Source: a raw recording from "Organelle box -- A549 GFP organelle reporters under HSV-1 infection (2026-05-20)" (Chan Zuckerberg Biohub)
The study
Live human lung adenocarcinoma cells (A549), each well carrying one GFP-tagged organelle marker, were left uninfected or infected with mCherry-tagged herpes simplex virus 1 at MOI 3 and imaged on a spinning-disk confocal. The collection allows organelles, nuclei and cell appearance to be compared with and without infection.

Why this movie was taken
It is one field of the uninfected control well D2 (9 fields; the infected comparison is well C2, 16 fields). Top left: GFP-MAP4, a microtubule marker, maximum projection that may not span the whole cell depth. Top right: label-free phase reconstructed from brightfield, one plane. Bottom left: the viral mCherry channel, one plane; no virus was added to this well. Bottom right: Hoechst (DNA), one plane. Eight frames, 3 h apart, at 0 to 21 h after virus was added to the infected wells; 0.349 µm per pixel. Fluorescence has fixed contrast and gamma 0.7, and the brightest parts can saturate. Bleaching, drift and focus are uncorrected. Cells can move, divide or detach unseen between frames. Fields of one well may overlap and are not independent replicates. The field was not chosen for what it shows.

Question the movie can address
Without infection, what happens over 21 h to the MAP4 signal, the nuclei, and cell number, shape and coverage, as a baseline for the infected well?

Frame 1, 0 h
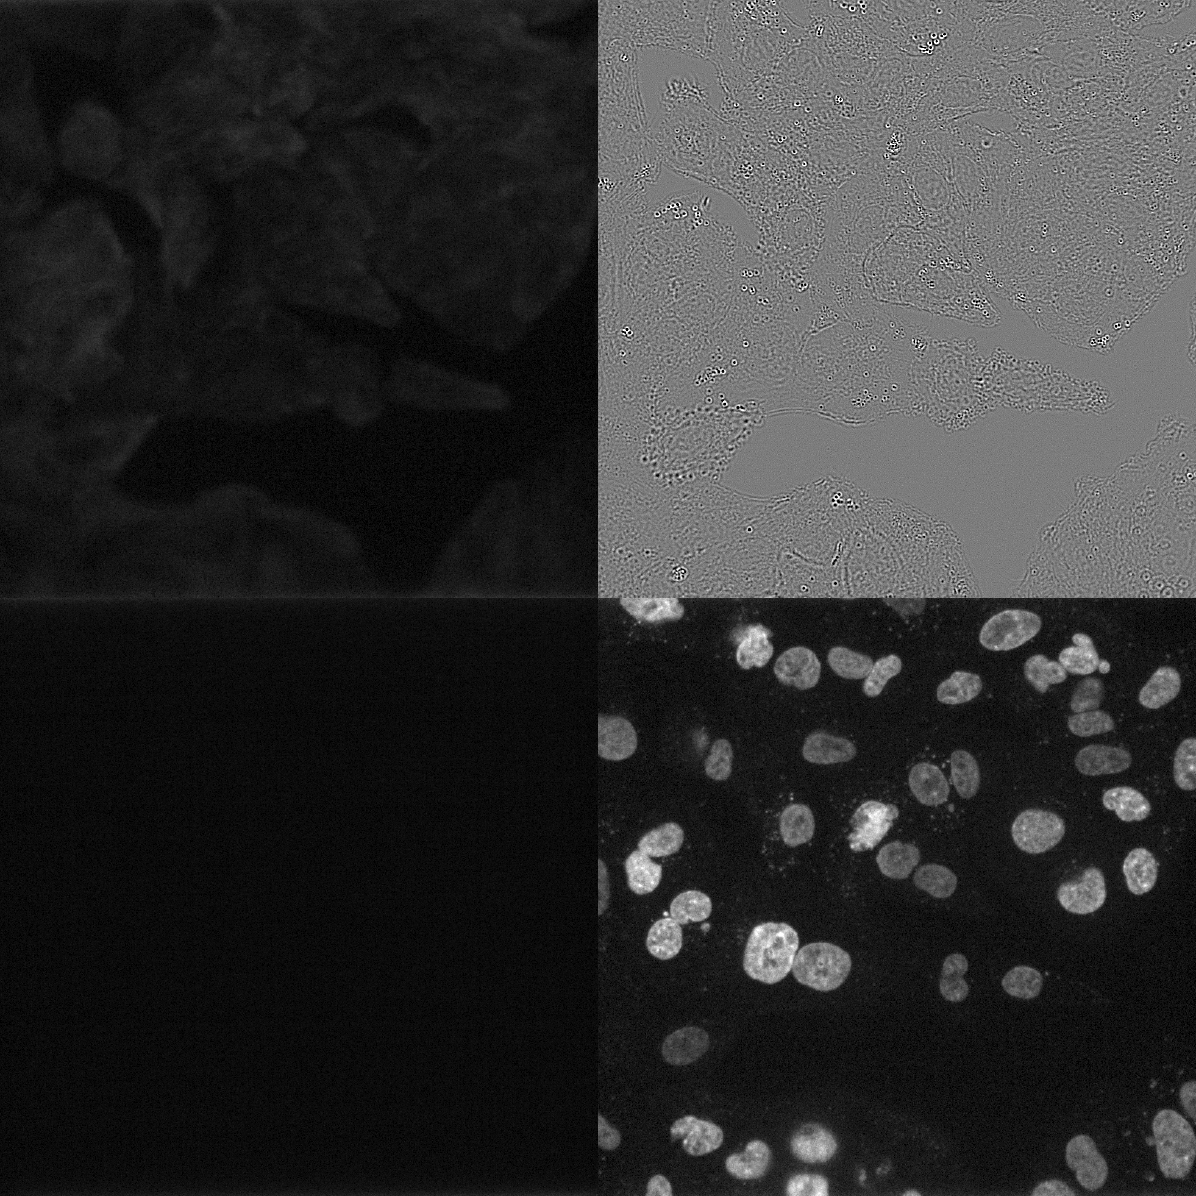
A549 cells are lung carcinoma epithelial cells that spread flat, adhere to one another in sheets and keep dividing when there is room. MAP4 binds along the microtubule lattice and stabilises it, so GFP-MAP4 reports the array that shapes the cell, carries organelles and is rebuilt into a spindle at mitosis. Herpesviruses use these tracks to reach the nucleus and later remodel nucleus and cytoskeleton, HSV-1 by dismantling microtubules through its ICP0 protein [PMC2882321]; this uninfected well shows what the cells do without that.

At the start the cells form an incomplete sheet, with broad contacts and bare channels, roughly an eighth of the field, into which edges and one tapered cell project. GFP-MAP4 is weak and soft but extends through the spread cytoplasm with faint fibrous texture, consistent with interphase arrays, although single microtubules are not resolved. Phase shows refractile granules clustered in many cells, probably vesicles or lipid droplets.

About fifty nuclei are in view, including those cut by the field edge, mostly smooth ovals with nucleoli excluding Hoechst, and I see no clear mitotic figure. Several are lobed, paired or accompanied by small DNA bodies resembling micronuclei, and a few are bright and ragged. Such variation is common in aneuploid tumour lines, but stress or early death could explain the ragged ones. The mCherry channel is empty, as expected without virus.

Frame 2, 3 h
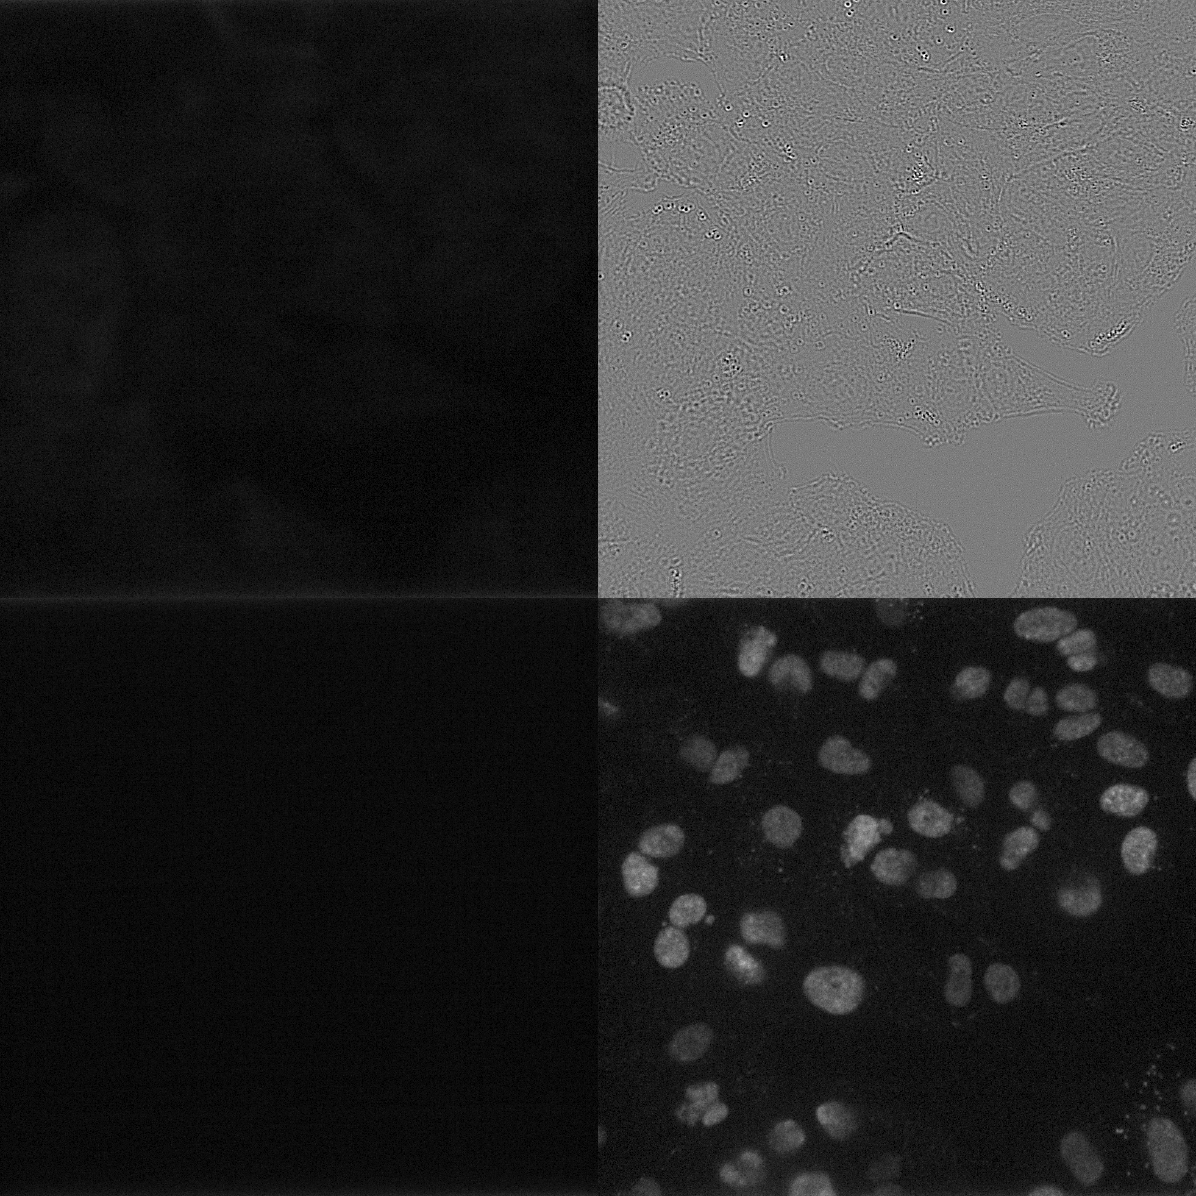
The uninfected cells are spreading and probably dividing. The large, brightly stained nucleus of a touching pair in the lower sheet is gone, and two smaller nuclei lie beside its surviving neighbour, as expected if mitosis was completed within these 3 h. A large nucleus near the right-hand sheet edge has likewise given way to one elongated nucleus and two small, blurred DNA bodies. Division is likely there too, but in this soft focus the two bodies could be parts of one lobed nucleus, so their size says nothing about how evenly the DNA was shared. Fragmentation or migration remains possible, since no spindle or metaphase was caught. A cell at the left edge has rounded up, which could be mitotic or detaching.

The granular cell beside the lower gap has flattened into the sheet, narrowing that end, while the tapered cell keeps its projection with a broadened tip.

GFP-MAP4 has almost vanished, yet the cells stay flat and extended, so wholesale microtubule loss is unlikely. Hoechst is also dimmer and blurrier, which points to focus and perhaps bleaching, so this drop cannot be read as MAP4 loss. mCherry remains empty.

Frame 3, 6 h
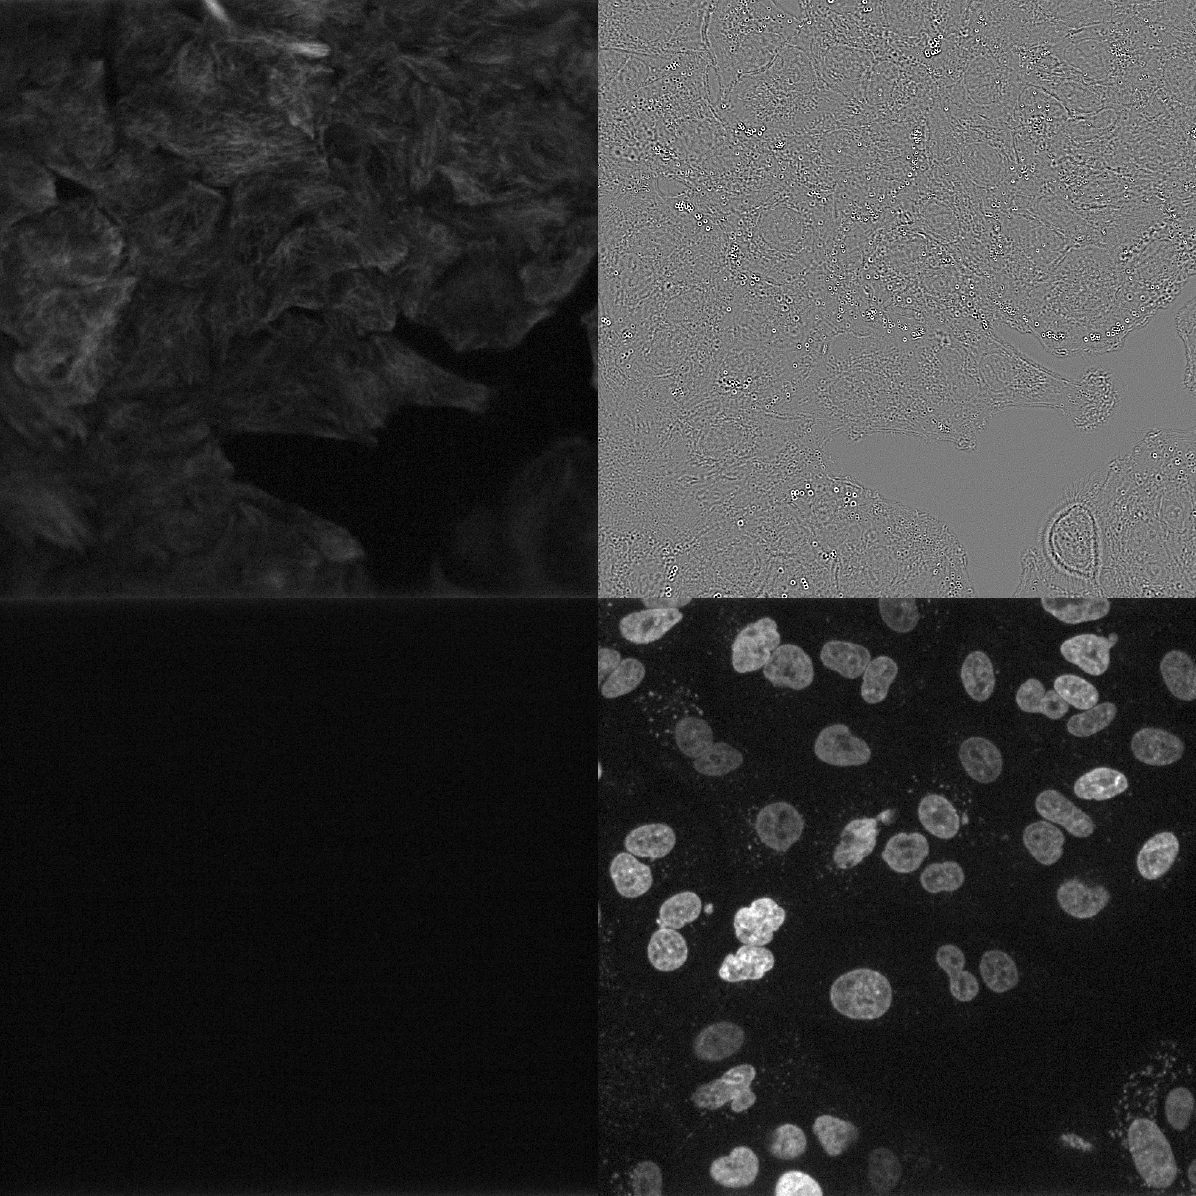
The uninfected cells keep cycling and closing their gaps. In the lower right group, a cell that was flat at 3 h has rounded up, with fine fibres radiating from it, probably retraction fibres. Its oval nucleus is now a short, ragged bar of DNA, most likely a metaphase plate, though I cannot resolve a spindle. The rounded cell at the left edge is gone and the nearby gap has nearly filled. A touching pair of nuclei there fits division and respreading, but migration could also explain it.

Near the right-hand sheet edge two interphase nuclei of similar size now lie where the blurred bodies were, which fits an ordinary division. In the lower sheet, the two nuclei that replaced the large bright one are back in focus as deeply lobed, strongly stained interphase nuclei, so those daughters have probably re-formed irregular nuclei.

GFP-MAP4 now shows curved, fibrous arrays filling the cells as nuclear edges sharpen, so the 3 h loss was mainly focus, not microtubule disassembly or bleaching. The signal is also about twice its 0 h level, so the first frame probably under-reported the array as well. The sheet has also advanced along the closed end of the lower gap. mCherry stays empty.

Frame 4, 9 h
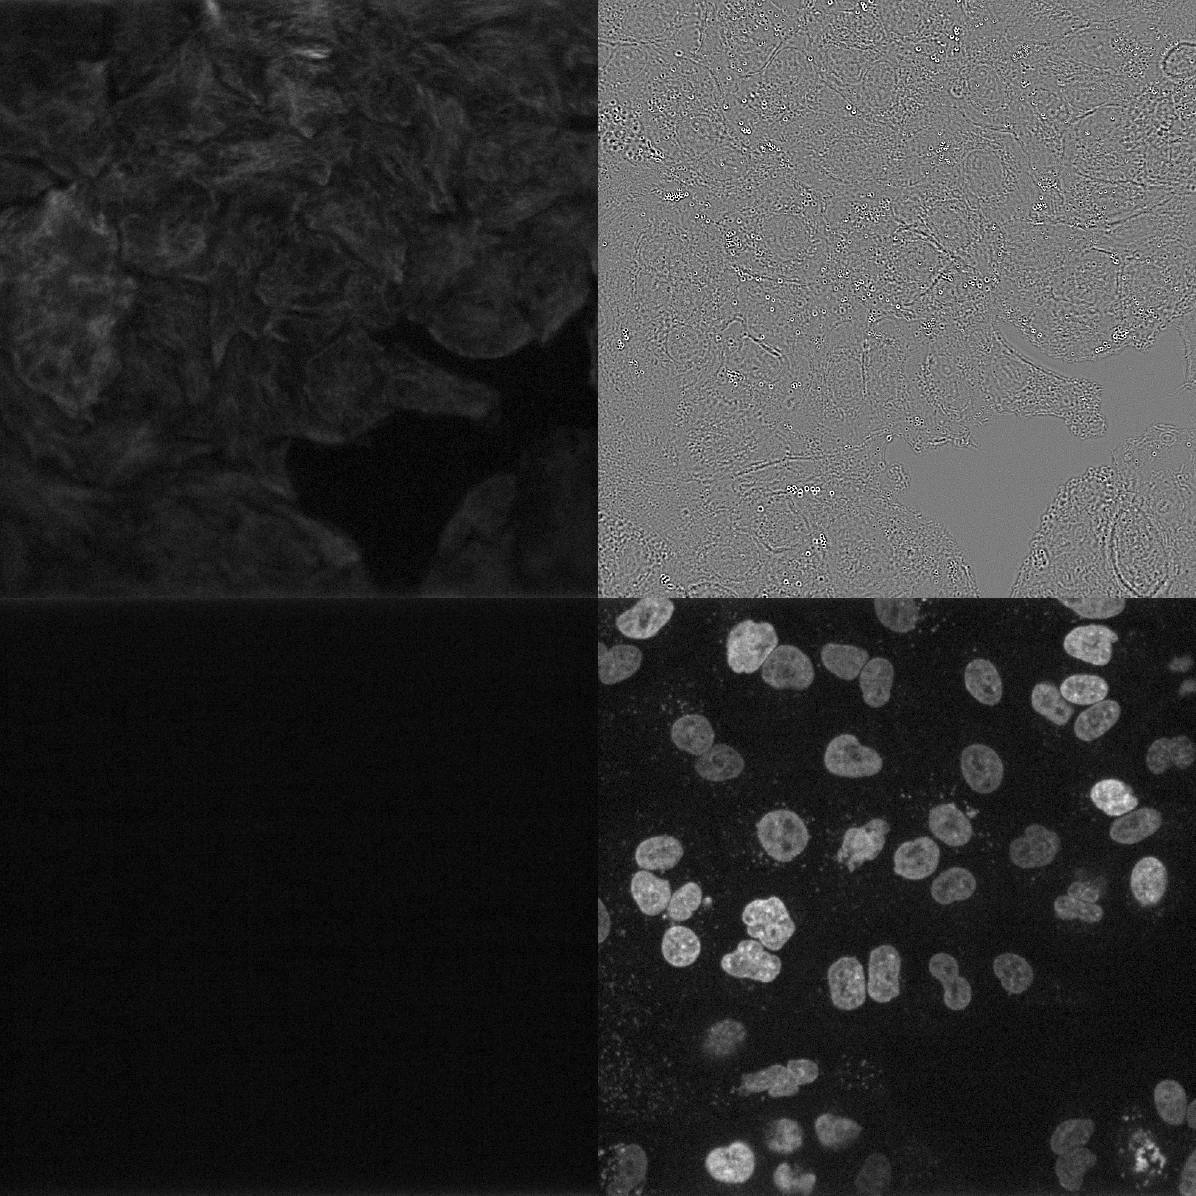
The uninfected cells are dividing steadily. In the lower right group, the cell with the DNA bar has flattened, and two touching interphase-like nuclei lie where the bar was, supporting my reading of metaphase followed by division. Its neighbour's large oval nucleus has condensed into bright, irregular clumps inside a rounded outline, most likely prometaphase, though fragmentation at death could look similar. At the inner end of the lower gap, one large nucleus has been replaced by two smaller, parallel nuclei, so mitosis probably began and finished within these 3 h. Near the right-hand sheet edge, a kidney-shaped nucleus has likewise given way to two overlapping ones, probably another division. A rounded cell at the upper right edge, with two small, blurred DNA bodies, may be in late mitosis.

The sheet has advanced further along the gap's closed end, and the lower right cells have respread into its margin. GFP-MAP4 stays dim but fibrous, as expected for persisting interphase arrays; I cannot resolve spindles. The ragged central nucleus persists without collapsing, which argues against rapid death. mCherry stays empty.

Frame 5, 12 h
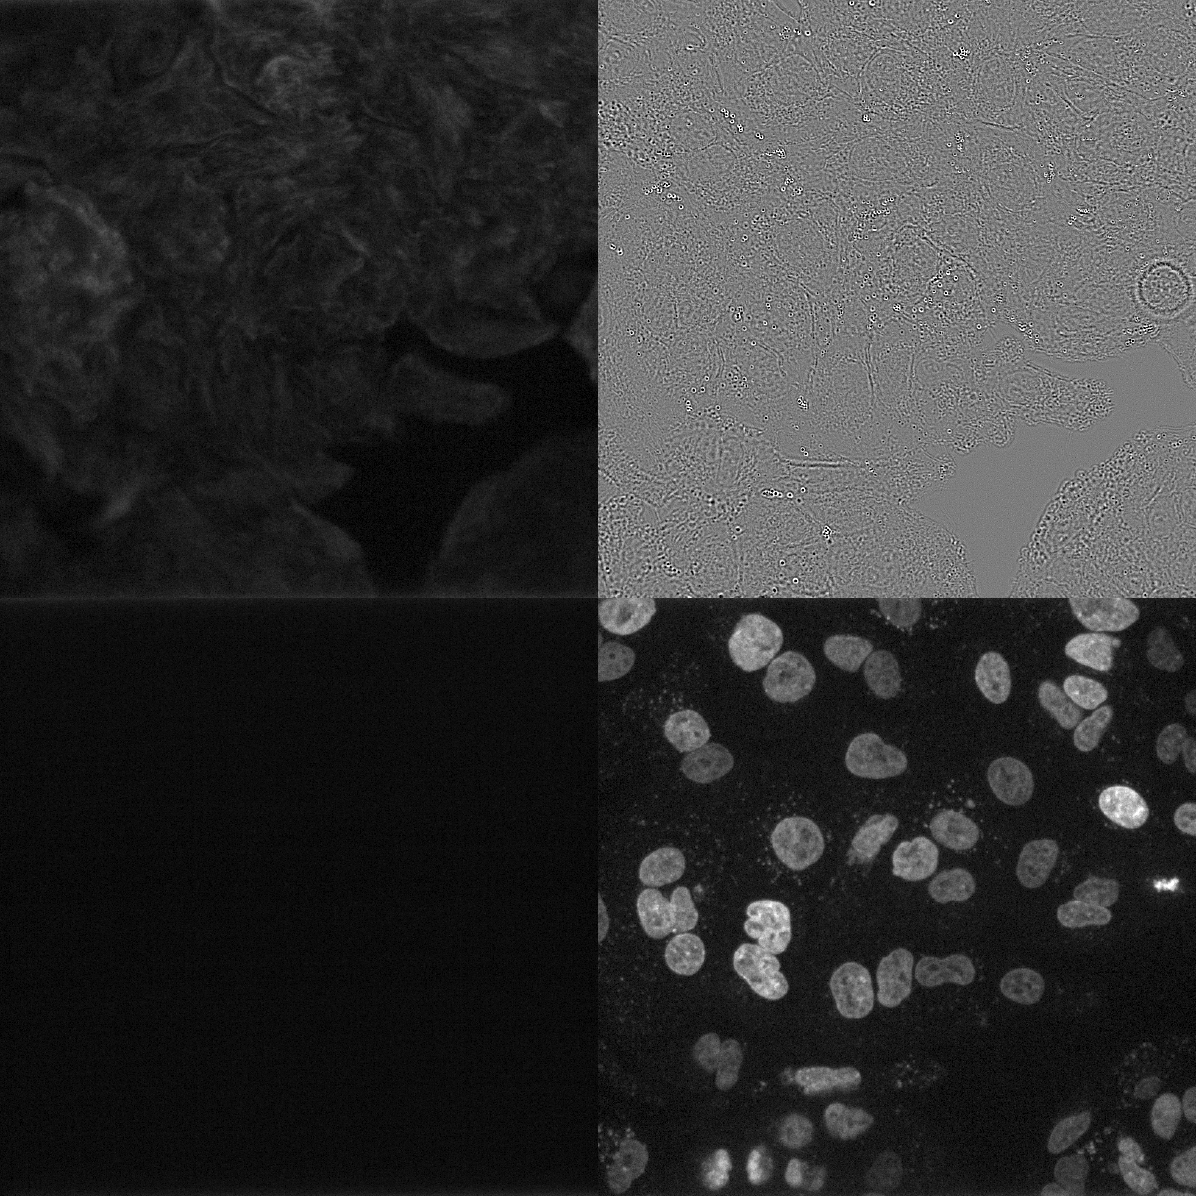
The uninfected cells are still dividing, and two earlier readings hold up. In the lower right group, the clumped DNA has given way to smooth-edged nuclei, one of them lobed, in flat cells, which supports prometaphase over death, though I cannot pair the daughters with certainty. At the upper right edge, the rounded cell has flattened where two dim interphase nuclei now lie, consistent with late mitosis at 9 h. In the sheet beyond the gap's closed end, one dim nucleus has become two touching ones with phase-visible lines between them, probably a division completed within 3 h.

Two new divisions are under way. At the right-hand sheet edge, a cell has rounded up and its oval nucleus has condensed into a short, bright bar, most likely a metaphase plate. Near the lower margin, two compact, parallel DNA bodies replace one bright nucleus, as in anaphase or telophase.

The sheet keeps filling the gap's closed end, probably by spreading and migration as well as division. The ragged central nucleus has smoothed and elongated, further weakening death. GFP-MAP4 is fainter but still fibrous; with nuclei sharp, bleaching or projection depth may contribute, and the rounded cell shows no spindle signal. mCherry stays empty.

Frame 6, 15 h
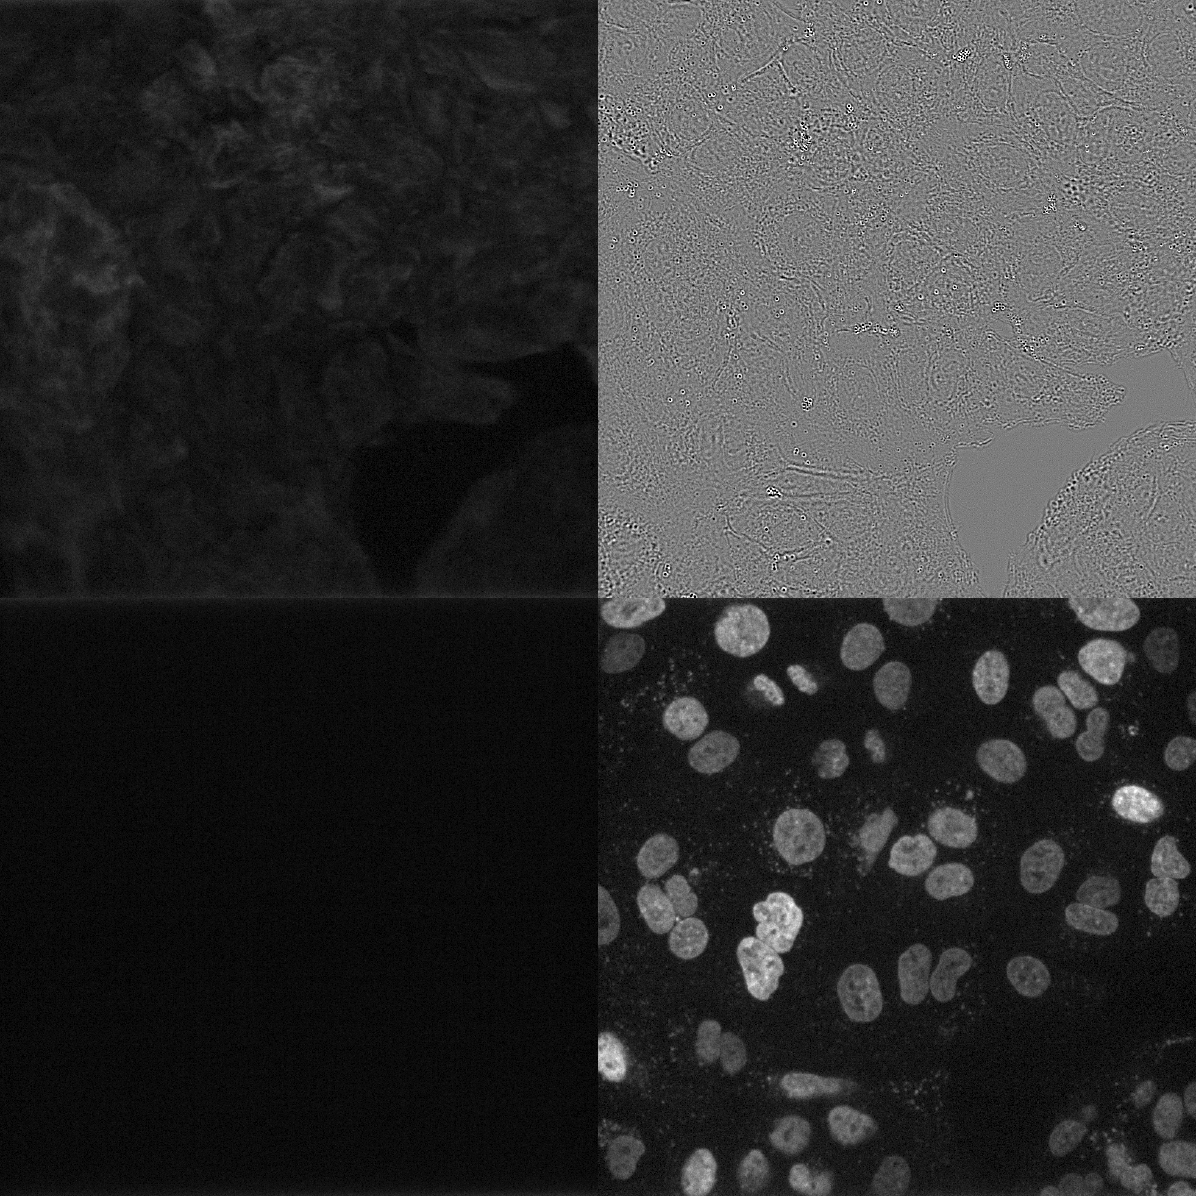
The uninfected cells keep dividing, and both mitoses seen at 12 h appear to have completed. At the right-hand sheet edge, the rounded cell has flattened and two interphase-like nuclei replace its metaphase bar. Near the lower margin, the paired DNA bodies have become smoother ovals, as expected when telophase chromatin decondenses.

Two more divisions have begun since. In the upper sheet, one nucleus of a touching pair has become two small, separated, parallel bars, most likely late anaphase or telophase; a phase-visible border between them may be the new cell boundary. Below, a single lobed nucleus has given way to two small, irregular ones, probably daughters re-forming their nuclei, though their unequal size may reflect focus.

Cells bordering the gap have spread into its inner end and narrowed the side channel beside the projecting cell. The central nucleus is ragged again, so its smoothing at 12 h was not lasting, but it has not collapsed. GFP-MAP4 is dimmer still while cells stay spread and faintly fibrous, which argues against wholesale microtubule loss; bleaching, projection depth and lower expression remain possible causes that the signal cannot separate. mCherry stays empty.

